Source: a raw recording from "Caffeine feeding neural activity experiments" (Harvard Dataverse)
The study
Five starved, tethered female Drosophila were imaged in 4-min trials before, during and after drinking sucrose alone (one fly), or sucrose with 8 mg/ml (one) or 40 mg/ml caffeine (three). Controls are pre-feeding trials and the sucrose-only fly; trials of one fly are repeated measures.

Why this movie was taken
It is one whole post-feeding trial of high-caffeine fly 1, starting 22.8 min after the start of its feeding trial (40 mg/ml caffeine + 8 mg/ml sucrose). No stimulus within the trial is described. Top left: two-photon cross-section of the cervical connective (axons between brain and nerve cord; dorsal up, inferred; paired giant fibres at the dorsal midline), pan-neuronal GCaMP6f (green, calcium) and tdTomato (magenta, anatomy), not motion-corrected. Top right: motion-corrected GCaMP dF/F; black 0 or less, blue 40%, red 100%, orange 200%, yellow 300%, white 400% or more; F0 from this trial's dim frames; residual motion can mimic signal, mainly at edges. Bottom: synchronised side view on an air-supported ball, head right; time-averaged, so movement blurs and steps are unresolved. 243 frames, 0.986 s each, each averaging 16 scans; about 0.48 µm/px across in the two-photon view.

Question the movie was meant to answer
Does axonal calcium activity change during this trial, where and when, and how does it relate to the fly's behaviour?

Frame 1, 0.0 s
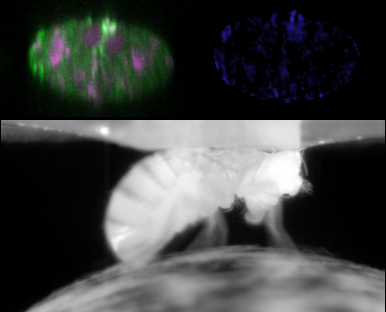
The cervical connective is the fly's neck cable: descending axons carry brain commands to the nerve cord's leg, wing and abdominal circuits, and ascending axons return information about movement and body state. Spikes admit calcium through voltage-gated channels, and GCaMP6f reports that calcium while tdTomato marks the axons regardless of activity. The two large, round, GCaMP-poor profiles flanking the dorsal midline are the giant fibres, descending axons known from other work to trigger escape.

This fly drank concentrated caffeine about 23 minutes earlier. Caffeine can inhibit phosphodiesterases and release calcium from ryanodine-sensitive stores, so the drug might alter axonal calcium directly as well as through behaviour. The trial asks whether this traffic changes, and whether the changes accompany movement.

For now, the connective is near its low baseline: most of the cross-section is dark or at weak dF/F, with modest elevation in axons at the dorsal midline beside the giant fibres and along one lateral margin, where residual motion could contribute. The fly is nevertheless not still, since its legs are smeared within this one-second average, though stepping cannot be told from struggling or grooming. Its abdomen is swollen, with the segments stretched apart, consistent with a large meal.

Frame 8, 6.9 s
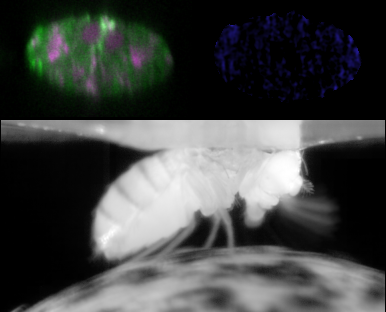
The fly switches from moving several legs to what is probably foreleg rubbing. By 6.9 s its middle and hind legs are sharply resolved and planted on the ball, while the forelegs are lifted in front of the head and blurred into a fan by rapid movement. The abdomen, curled down toward the ball until about 6 s, has straightened backward, so the abdominal muscles changed posture along with the legs.

The connective stays near baseline through this switch. The weak dF/F speckle comes and goes between frames, and the dorsal-midline elevation beside the giant fibres has faded to that level. The faint lateral increases now coincide with a small shift of the tissue, so motion could explain them. From other work, a few descending neurons can trigger front-leg grooming, and local nerve-cord circuits pattern the rhythm. Such sparse traffic could be missed here, so a quiet cross-section does not mean silent command axons.

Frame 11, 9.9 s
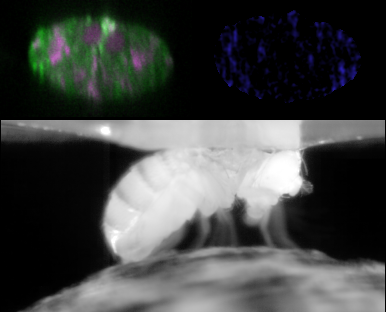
The fly ends the foreleg bout and returns to moving many legs, probably walking. Its forelegs are still fanning in front of the head at 7.9 s, though a middle leg has already changed position; by 8.9 s the forelegs are down toward the ball and several legs are smeared. The ball's pattern is smeared too, so the legs are probably now driving it rather than just bracing. The abdomen curls down and forward at the same step, back toward its opening posture, suggesting that abdominal and leg motor programs switch together.

In the connective, weak dF/F rises in both lateral bundles and in small patches on either side of the interior at 8.9 s, and persists at 9.9 s, when axons at the dorsal midline also rise slightly. In other flies, walking engages both descending and ascending axons, so this could be locomotor command or leg feedback. The interior patches are harder to blame on edge motion, but the tissue also shifted, and the rise is small. The giant fibres stay dark.

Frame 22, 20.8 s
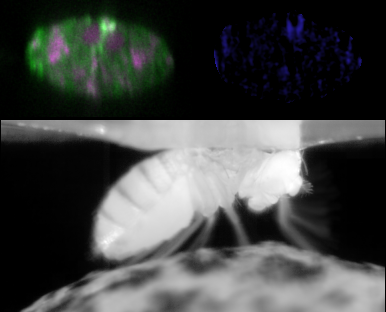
The fly stops driving the ball within about a second, keeps shifting its legs with little travel, then begins what is probably another foreleg bout. The ball's pattern is already sharp at 10.9 s, while several legs remain blurred through 18.8 s and the proboscis seems to reach down several times. The forelegs begin sweeping and the abdomen straightening at 19.8 s; by 20.8 s both are clear, repeating the pairing of postures seen near 6.9 s.

The lateral and interior dF/F falls to sparse speckle as the ball stops and stays there through 18.8 s. That drop fits traffic tied to ball-driving rather than leg movement in general, although less tissue motion could also explain it.

At 20.8 s, axons at the dorsal midline beside the giant fibres rise weakly, with a fainter patch nearer the ventral interior. Midline GCaMP relative to tdTomato is about 35-40% above its level at 14-19 s, favouring a real calcium rise. It may accompany the posture change, but the earlier foreleg bout lacked a comparable rise, so it is not a fixed grooming signal. The giant fibres stay dark.

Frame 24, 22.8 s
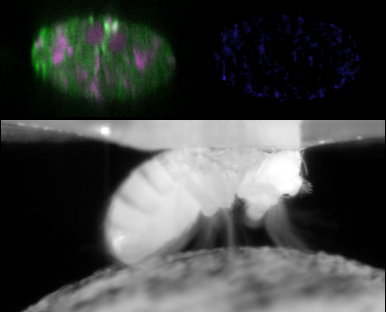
The fly breaks off the foreleg bout and drives the ball again, reversing its posture within about one second. At 21.8 s the forelegs still fan in front of the head over planted hind legs. By 22.8 s several legs and the ball's pattern are smeared, and the abdomen has curled down and forward. This second joint switch strengthens the idea that leg and abdominal programs are coordinated. The proboscis also reaches down at 21.8 s and remains partly extended. Its motor neurons lie in the brain, but in other flies some ascending neurons report proboscis extension to the brain (PMC10076225), so neck axons could follow it too.

The dorsal-midline axons keep their weak dF/F at 21.8 s, then fall to speckle as the posture flips, while raw GCaMP there dims relative to tdTomato. GCaMP6f can decay that fast once firing stops, so these axons may have followed the foreleg bout or extended abdomen, though tissue shift could contribute. The lateral bundles barely rise with the renewed ball motion, weakening the suggested link to vigorous walking.

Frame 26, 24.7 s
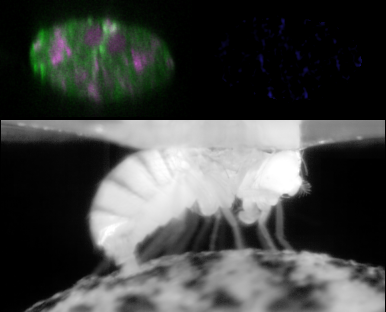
The fly stops driving the ball and settles on its forelegs while its abdomen begins a separate movement. By 24.7 s the forelegs are sharply planted and the ball pattern is clear, but the hind legs remain smeared beneath the abdomen. The abdomen swings back over about two seconds, and its tip narrows into a short column that spreads where it meets the ball. The column probably includes material already emerging from the tip, so defecation after the large meal is likelier than posture alone; egg-laying-like probing remains possible because no separate droplet or egg is visible. This stepwise change shows that abdominal posture can vary beyond the two leg-linked states seen earlier.

The connective becomes quieter, its weak scattered dF/F thinning to sparse speckle by 23.8 s and staying there. The fall follows the ball's slowing, but is too small and too motion-prone to restore the walking link. No axon group clearly rises with the abdominal movement, which local nerve-cord circuits could drive with little descending traffic.

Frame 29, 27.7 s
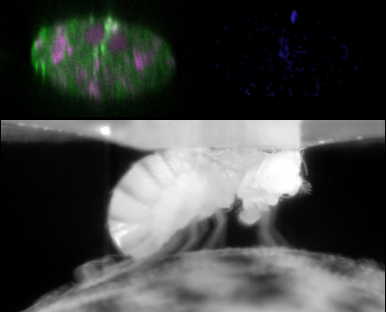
The fly releases material from its abdominal tip, then walks away from it. At 25.7 s the hind legs are planted and the narrowed column still joins tip to ball. By 26.7 s a translucent blob lies just behind the tip, and by 27.7 s it has been carried rearward as the ball smears, the legs blur and the abdomen curls forward. This is probably defecation, with hindgut and abdominal muscles expelling fluid after the large meal; an egg is less likely but not excluded.

Medial axons just ventral to the giant fibres rise weakly at 25.7 s, after the column first touched the ball but before the blob separates. They stay up at 26.7 s and weaken, without vanishing, at 27.7 s. Their GCaMP also rises relative to tdTomato, and their interior position and the planted legs argue against edge motion or walking. They may carry abdominal command or, since they rise after the column appears, sensory feedback, though one event cannot establish either. As walking resumes, a separate patch rises at the dorsal-midline edge, where motion could contribute. The giant fibres stay dark.

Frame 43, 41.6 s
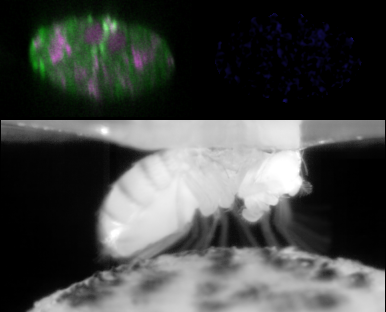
The fly walks, with a slowdown partway, and then probably begins another foreleg bout. The expelled blob is carried farther behind the fly by 29.7 s and is gone from view by 32.7 s, so the ball is turning the way forward walking would drive it. The ball's pattern is clearer at 36.6 s, but the abdomen stays mostly curled. By 41.6 s the ball is nearly still, the abdomen has swung back and a foreleg sweeps before the head, repeating the paired posture switch.

The medial axons' remaining dF/F fades by 29.7 s. Despite continued walking, the connective shows mostly flickering speckle, so this section lacks a strong walking signal. That is unusual: in the sucrose-fed and unfed flies of the same study, lateral bundles brighten whenever the ball is driven hard. The dorsal-midline edge brightens only briefly at 32.7 s and does not rise with the new foreleg bout, which weakens its proposed link to that posture, although the bout may have only just begun.

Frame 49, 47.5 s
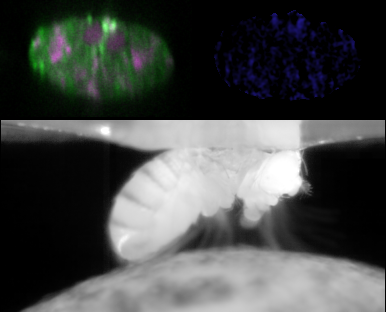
The fly abandons the possible foreleg bout and returns to driving the ball in bursts, probably stop-and-go walking. The ball smears strongly at 43.5 s, slows through 46.5 s as the forelegs come down, then smears again at 47.5 s with many legs blurred and the abdomen curled forward. Forelegs also sweep before the head during both bursts, so the 41.6 s sweep was weaker evidence for grooming than I suggested.

Axons at the dorsal midline, with a small group above one giant fibre, rise weakly at 44.5–45.5 s, nearly fade at 46.5 s and rise again at 47.5 s. They stay quiet in the first burst and appear as it slows, so they do not simply track walking speed; tissue shift may contribute at this edge. At 47.5 s weak dF/F also spreads through the ventral interior and lateral bundles, resembling 8.9 s. This could be leg command or feedback, but the first burst lacked it, and one frame cannot exclude motion. The giant fibres stay dark.

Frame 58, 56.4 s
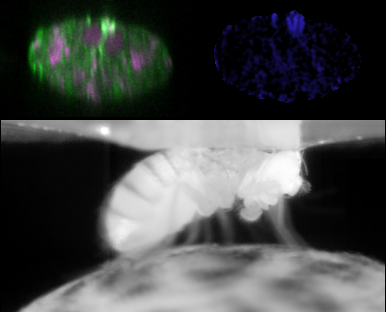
The fly keeps up its stop-and-go walking, nearly pausing at 51.5 s, driving the ball hard again at 52.5-55.4 s, then slowing somewhat by 56.4 s. Its abdomen shifts slightly back from 54.4 s, and its outline is blurred by movement at 56.4 s.

The ventral and lateral dF/F seen at 47.5 s collapses to speckle by 49.5 s, although the legs still move, so it was not a sustained walking signal. During the near-pause, a sliver at the dorsal-midline edge reaches about 70%, but the opposite rim lights up too while the interior stays dark and midline GCaMP relative to tdTomato is unchanged. Tissue displacement is therefore likelier than a calcium burst.

The later rise is more convincing: axons at the dorsal midline and the small group above one giant fibre brighten at 54.4 s, dip at 55.4 s and are broadest at 56.4 s, with faint interior dF/F, and here GCaMP rises relative to tdTomato by about a fifth. They begin during vigorous walking as the abdomen shifts, so they may carry signals for changing posture or a general active state rather than speed. Neighbouring giant fibres stay dark.

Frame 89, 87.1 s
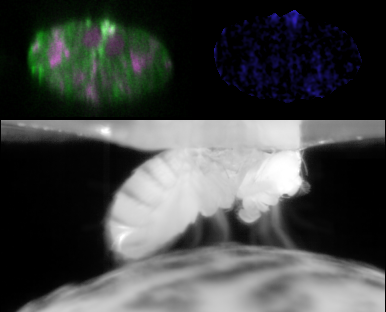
The fly stays in its walking state for most of this half-minute. Legs are blurred throughout, and the ball smears at varying strength. The abdomen shows brief small shifts but returns to its curl near the ball, so the swing at 56.4 s did not become a lasting posture change. At 81-83 s a smeared object rides over the ball from ahead toward the forelegs; it could be the earlier deposit carried round by forward walking.

The dorsal-midline axons change intermittently instead of tracking this walking. Their dF/F is gone at 58.4 s, returns at 59.4-61.4 s, is absent at 66.3 s, returns at 71.3 s with faint ventral-interior dF/F, then drops to speckle at 77.2 and 82.1 s before weak rises at 85.1 and 87.1 s. Quiet during strong ball motion again argues against a speed signal. A general active state also fits less well, because the fly remained active while these axons fell quiet.

The signal forms a rim around a dark core at 61.4 and 71.3 s, and hugs the tissue edge at 87.1 s, so displacement probably shapes the pattern. Yet at 60-61 s midline GCaMP also rises relative to tdTomato, as at 56.4 s, so part of the change is probably calcium. The giant fibres stay dark.

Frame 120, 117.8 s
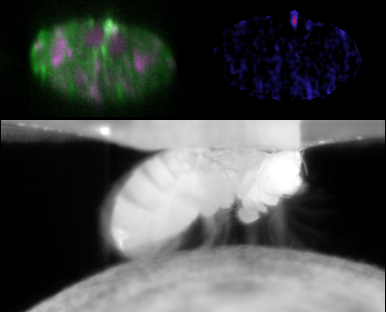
The fly stays in its active, probably walking state for another half-minute: its legs blur throughout, and the ball's pattern stays smeared, most completely near 112 s. The abdomen is not fixed: it extends back slightly around 93-96 s, curls close to the ball from 98 s, straightens a little around 112-115 s and has a ghosted edge at 117.8 s. At 93-96 s a translucent lump lies behind the tip and is carried rearward. It may be a second release during the extension or the earlier deposit coming round again; no column from the tip is seen. Persistent activity fits caffeine arousal, but this trial alone cannot separate it from tethering or the meal.

The dorsal-midline axons brighten in two bouts, at 89-93 s and 107-112 s, reaching about 100%, with weak ventral-interior dF/F alongside. GCaMP there rises relative to tdTomato by about a quarter, so these are probably calcium, yet the ball keeps moving while they fade around 98 s. The brightest frame, above 100% at 101.9 s, is different: both lateral margins light up too and the GCaMP-to-tdTomato ratio hardly changes, as at 117.8 s, so those two are probably tissue motion. The giant fibres stay dark.

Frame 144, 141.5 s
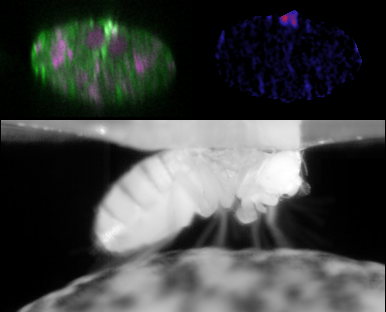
The fly walks with brief pauses, then eases off and begins extending its abdomen. The ball is heavily smeared for most of this stretch but is clearer at 128.7 s and almost clear at 130.6 s, is driven hard again at 137.6-138.6 s and is nearly still at 141.5 s. By then the abdomen has swung back and its tip has lifted, while some legs still blur and the forelegs sweep faintly before the head. The abdominal movement at 117.8 s did not become a lasting switch, since the curl largely persisted until now. At 136-140 s a rough lump on the ball again passes behind the fly, consistent with a deposit carried round, without an obvious new release.

Dorsal-midline dF/F is weak and intermittent at 121-128 s and gone at 129.6 s despite strong ball motion, again arguing against a speed signal. It returns at 130.6 s as the ball pauses, then stays up through 141.5 s, at roughly 50-100%, through both walking and slowing. GCaMP relative to tdTomato rises with it, from about 1.15 to 1.5, so this ten-second elevation is probably calcium. It long precedes the abdominal shift, which makes it a poor signal for that posture. At 141.5 s the strongest signal hugs a distorted tissue edge, so displacement may inflate that frame. The interior stays at weak speckle and the giant fibres stay dark.

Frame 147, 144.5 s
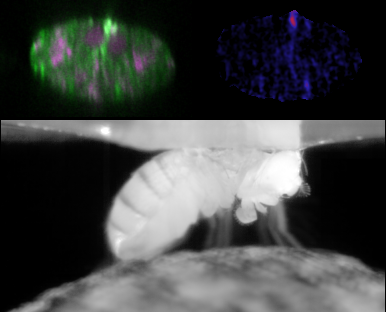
The fly cancels its abdominal extension and goes back to walking within about two seconds. The abdomen is already curling down at 142.5 s, while a middle leg is planted and the ball's pattern is still fairly clear. The ball smears only from 143.5 s, as the legs blur and the curl deepens through 144.5 s. Here the abdominal muscles seem to lead the stepping, so the two programs are coupled but need not start together.

Dorsal-midline dF/F falls to weak levels at 142.5 s, then returns to about 100% at 143.5–144.5 s in a narrower spot. The raw GCaMP blurs during the dip, so tissue movement may have caused it. The return spans the renewed curl and walking, so these axons do not simply signal an extended abdomen. Small paired ventral patches, weakly present at 141.5 s, are clearer at 143.5 s, and one persists. Their symmetry and interior position fit bilateral axon traffic, though they remain faint. The giant fibres stay dark.

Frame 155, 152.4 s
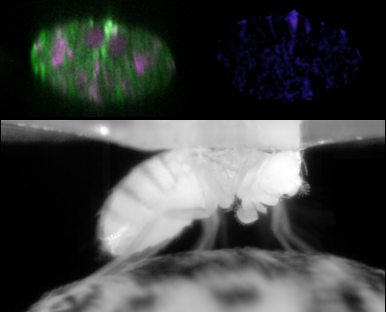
The fly brakes from walking while its legs keep working, then begins to swing its abdomen back. The ball smears through 147.5 s, clears from 148.5 s and is nearly still at 150.4 s. The hind leg held across the abdomen and the sweeping forelegs therefore suggest stepping in place or probably grooming. The abdomen stays curled through 150.4 s; at 151.4 s its outer edge is ghosted, and by 152.4 s it is less curled, so here the posture change follows the slowing of the ball by a few seconds.

The dorsal-midline axons fall quiet at 146.5-147.5 s, during walking, and remain weak through 149.4 s. They reach about 100% at 150.4 s, while the abdomen is still fully curled, and slightly more at 151.4 s, when a faint streak extends down the midline, then weaken at 152.4 s. Midline GCaMP relative to tdTomato rises by about a tenth over these frames, so part of the change is probably calcium, although the size of the dF/F rise may be inflated at this edge. The rise accompanies the ball's stopping and comes about a second before the abdomen moves, so it could prepare the change or report the halt, but it is not feedback from the new posture. The paired ventral patches fade by 148.5 s, and the giant fibres stay dark.

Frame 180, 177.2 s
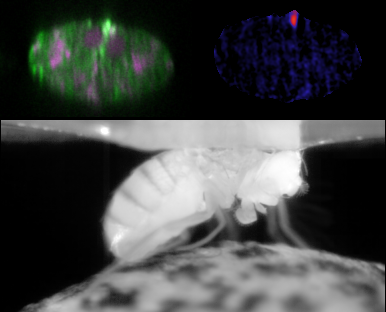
The fly alternates between driving the ball and nearly stopping, and the abdominal swing seen at 152.4 s does not last. The abdomen is curled at 156.4 s, swings back with its tip lifted at 159-161 s, and is mostly curled again from 164.3 s. The ball is partly smeared in many views, driven hard around 165 and 174 s, but nearly still with planted legs around 168-171 s. By 177.2 s it has slowed again and a middle leg is sharply resolved while the forelegs still sweep faintly before the head.

The dorsal-midline axons fluctuate strongly without matching these states. They reach about 100% or more at 155-158, 164-166 and 177.2 s, but are weak at 160-162 s, when the abdomen is most extended, and nearly silent at 168.2 s, when the ball is almost still. Their next rise, to about 80% at 171.2 s, comes while the fly stands, so neither posture nor ball-driving sets their activity. The signal recurs as a compact spot just inside the edge and GCaMP falls and rises with it relative to tdTomato, which fits intermittent bursts in a few axons. Still, the tissue shifts at 177.2 s, so displacement may add to it; the isolated lateral-edge spot at 173-174 s is probably motion. The interior stays weak and the giant fibres dark.

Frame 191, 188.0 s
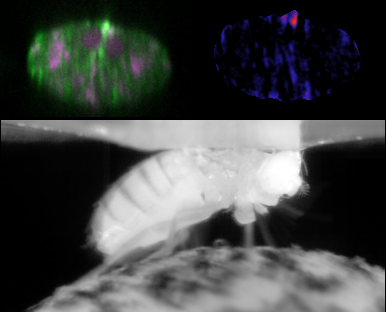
The fly slows its ball-driving and makes brief abdominal extensions. The ball is partly smeared through 180.1 s, clear from about 181 to 186 s, then smeared again at 187-188 s, while the legs keep shifting and the forelegs sweep intermittently. The abdomen is swung back with a ghosted edge at 182-183 s, curled again by 184.1 s, and back once more at 188.0 s, so its muscles are reversing posture within a few seconds without vigorous walking.

The dorsal-midline axons now stay elevated, dipping to about 60% at 180.1 s and peaking above 140% at 184-185 s, through both curled and extended postures. A compact spot that holds its place this way favours sustained calcium over displacement alone, and it is steadier than the bursts before 177 s. Prolonged firing or a direct caffeine effect on calcium could explain it.

Medial axons ventral to the giant fibres brighten together with that peak, as a streak down the midline that is strongest at 184-186 s and weakens at 187 s. Their GCaMP rises relative to tdTomato in fairly still tissue, so more axons are probably joining. At 188.0 s the tissue has shifted sideways and its margins light up too, so the streak and ventral patch in that frame may be motion. The giant fibres stay dark.

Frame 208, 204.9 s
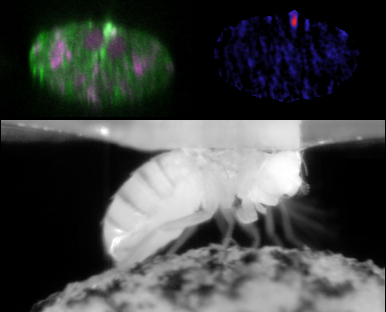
The fly largely stops driving the ball and holds what is probably a long bout of foreleg rubbing. The ball's pattern is slightly soft at 191-192 s and sharp from 193 s, apart from one short push at about 203 s. The supporting legs are mostly planted, with small repositionings, while faint foreleg fans recur before the head through 204.9 s. The abdomen re-curls by 191.0 s and then holds fairly steady, so the foreleg bout does not require the extended abdomen I paired with it earlier.

The dorsal-midline axons dip to about 55-70% at 191-192 s, then stay near 100% or a little above, strongest around 202 s and unaffected by the short push. Because raw GCaMP is bright there relative to tdTomato and the tissue is fairly stable, sustained calcium is now more plausible. Persistence without ball-driving fits prolonged firing, an internal state or direct caffeine action, although slow tissue drift could also contribute.

The medial axons below the giant fibres do not return to baseline. Their streak is weaker than at 185 s but recurs in most frames, and their GCaMP-to-tdTomato ratio stays above its level before 180 s. A smaller, persistent calcium rise in a second axon group is therefore likelier than motion. The giant fibres themselves stay dark.

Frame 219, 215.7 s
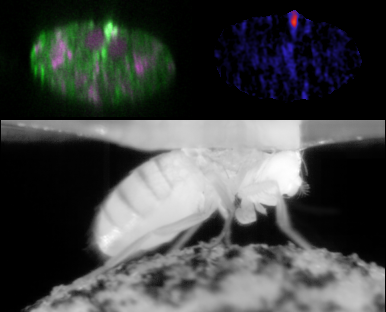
The fly's probable foreleg rubbing becomes intermittent as its abdomen starts to extend. The foreleg fan is broad through 208.8 s, then weakens, and by 215.7 s only a faint streak remains beside a clearly planted foreleg. The abdomen shifts back with a ghosted edge at 211.8 s, partly re-curls at 213.8 s, then straightens with its tip raised at 215.7 s. The ball stays mostly clear, so these muscles are changing posture without sustained walking.

The dorsal-midline axons remain elevated in every frame, dipping to about 70% at 211.8 s before recovering to slightly above 100%. Persistence through rubbing and its decline favours prolonged calcium elevation over a grooming signal. The medial axons ventral to the giant fibres also stay raised throughout, with a brief dip at 211.8 s, and a small ventral patch comes and goes. Both groups dip together as the abdomen first shifts; the brief movement could dim them optically. Their continued elevation on either side of it means they are not a simple posture readout. The giant fibres stay dark.

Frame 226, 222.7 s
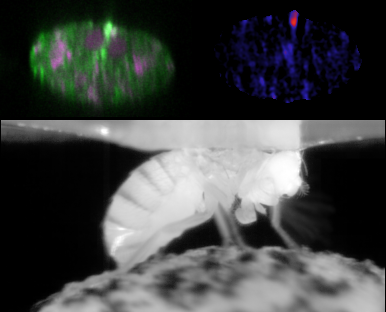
The fly resumes probable foreleg rubbing while slowly curling its abdomen down. A fan of moving foreleg returns at 216.7 s and is broad again by 222.7 s, over a mostly clear ball. The raised tip drops close to the ball between 216.7 and 219.7 s, then the curl deepens gradually, so abdominal muscles change posture during rubbing without sustained walking. No expelled material is visible.

The dorsal-midline axons stay near 100% or above throughout. The medial axons just below the giant fibres remain on their raised plateau and climb slightly further: they brighten at 216.7 s, with the tip raised, and again at 218.7-219.7 s, with it near the ball, then ease only a little by 222.7 s. Their interior position, the stable tissue and a small rise in GCaMP relative to tdTomato favour calcium over edge motion. Medial axons in a similar place rose at the 25.7 s release, so command or feedback for the abdominal tip is possible, but here they brighten in both tip positions and do not grow as the curl deepens. The giant fibres stay dark.

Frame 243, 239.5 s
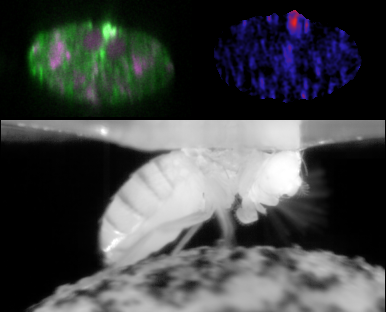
The fly ends the trial alternating probable foreleg rubbing with small leg repositionings, still without driving the ball hard. The foreleg fan is broad at 231.6 s, weakens as the forelegs stand on the ball around 233-236 s, and is broad again at 239.5 s. The abdomen's deepening curl reverses: its edge is ghosted at 236.5 s, and by 239.5 s the body is straighter and the tip has shifted backward.

The dorsal-midline axons stay near 100% or above, broadest at 228.6 and 239.5 s. The medial axons ventral to the giant fibres reach their highest level of the trial around 231.6 s without an abdominal switch, which weakens their proposed link to the tip. In the last frame weak dF/F spreads through the interior, and raw GCaMP is at its highest for the whole section and the midline while tdTomato barely changes. A small general calcium rise is therefore plausible, though one frame with a slight tissue shift cannot prove it.

Over the trial, both axon groups climbed gradually rather than switching on: GCaMP relative to tdTomato ended about 30% higher at the dorsal midline and 40-50% higher in the medial axons than in the first 40 s, across several behaviours, with tdTomato steady. Prolonged firing or direct caffeine action could explain this; a slow tissue drift of about 2 µm could contribute. The giant fibres stayed dark.

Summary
The cervical connective carries descending commands and ascending feedback between brain and nerve cord, and GCaMP6f reports spike-related calcium in its axons. About 23 minutes after drinking concentrated caffeine, this fly alternated bouts of probable walking and foreleg rubbing, with its abdomen often curling or extending alongside. Near 25–27 s it released a translucent blob from its abdominal tip, probably faeces. Another lump behind the tip at 93–96 s was either a second release or the first deposit carried round on the ball. The fly was mostly in stop-and-go walking from about 43 to 147 s, drove the ball less from about 150 s, and after 190 s largely rubbed its forelegs.

Most of the cross-section stayed near baseline. Axons at the dorsal midline, beside the giant fibres, showed weak intermittent rises early and larger bouts from about 89 s, and from about 180 s were never silent, mostly near or above 100%. Medial axons ventral to the giant fibres rose briefly at 25.7 s, then climbed slowly and were clearly raised from about 184 s to the end. The giant fibres stayed dark, but they contain little GCaMP, so this does not prove they were silent.

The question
The movie answers it partly. Calcium signal changes mainly in these two axon groups, and as a gradual ramp with bursts on top. Between the first and last 40 s, GCaMP relative to tdTomato rose about 30% at the dorsal midline and 40–50% in the medial axons, while tdTomato stayed level and the giant fibres barely changed. The ramp is therefore unlikely to be pure edge motion, though the tissue drifted by about 2 µm. A few bright edge events, such as 101.9 and 117.8 s, probably are motion.

The signal does not track one behaviour. The dorsal midline was quiet both during walking (129.6, 147.5 s) and near standstill (168.2 s), spanned curled and extended abdomens (182–188 s), and persisted through rubbing and pauses (193–239 s). Lateral bundles barely responded to ball-driving here, whereas in the sucrose-fed fly at 31 min and an unfed fly they brightened clearly with it. Neither of those trials, nor that of a second high-caffeine fly at 5 min, showed a comparable ramp. A third high-caffeine fly's trial opened with a strong elevation across much of the connective that faded within about 40 s; no such event or travelling wave occurred here. With one trial per fly, the ramp and the weak walking signal cannot be attributed to caffeine.

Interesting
1. The dorsal-midline and medial axons climbed over minutes while ball-driving first rose and then declined. This could reflect prolonged firing, an internal state such as gut fullness, or caffeine-induced calcium release. I am fairly sure of the rise, unsure of its cause. Test: compare this fly's other trials and more sucrose flies using tdTomato-normalised signals, then label these axons, record their spikes and block ryanodine receptors.

2. Lateral axons, which follow walking in the comparison flies, were nearly flat here. In other work most recorded descending neurons encode walking (PMC9605690) and ascending neurons mainly encode it too (PMC10076225), so the loss is notable. A different imaging depth, weaker walking or the drug could explain it. Confidence in the difference is moderate, in its cause low. Test: compare the same fly before and after feeding at matched ball speed.

3. Medial axons rose at 25.7 s, after a column joined the tip to the ball and before the blob separated. They might carry abdominal command or feedback, but they later strengthened with the tip both raised and lowered, and at 231.6 s without a posture switch. Confidence is low. Test: align many excretion events, using dyed food, and silence candidate axons.

4. Abdominal curling usually accompanied ball-driving, yet led it at 142.5 s and dissociated from it around 194–205 s. Separable, coordinated motor programs are likely. I am fairly sure of the pattern. Test: track posture at high speed while activating walking or grooming neurons.

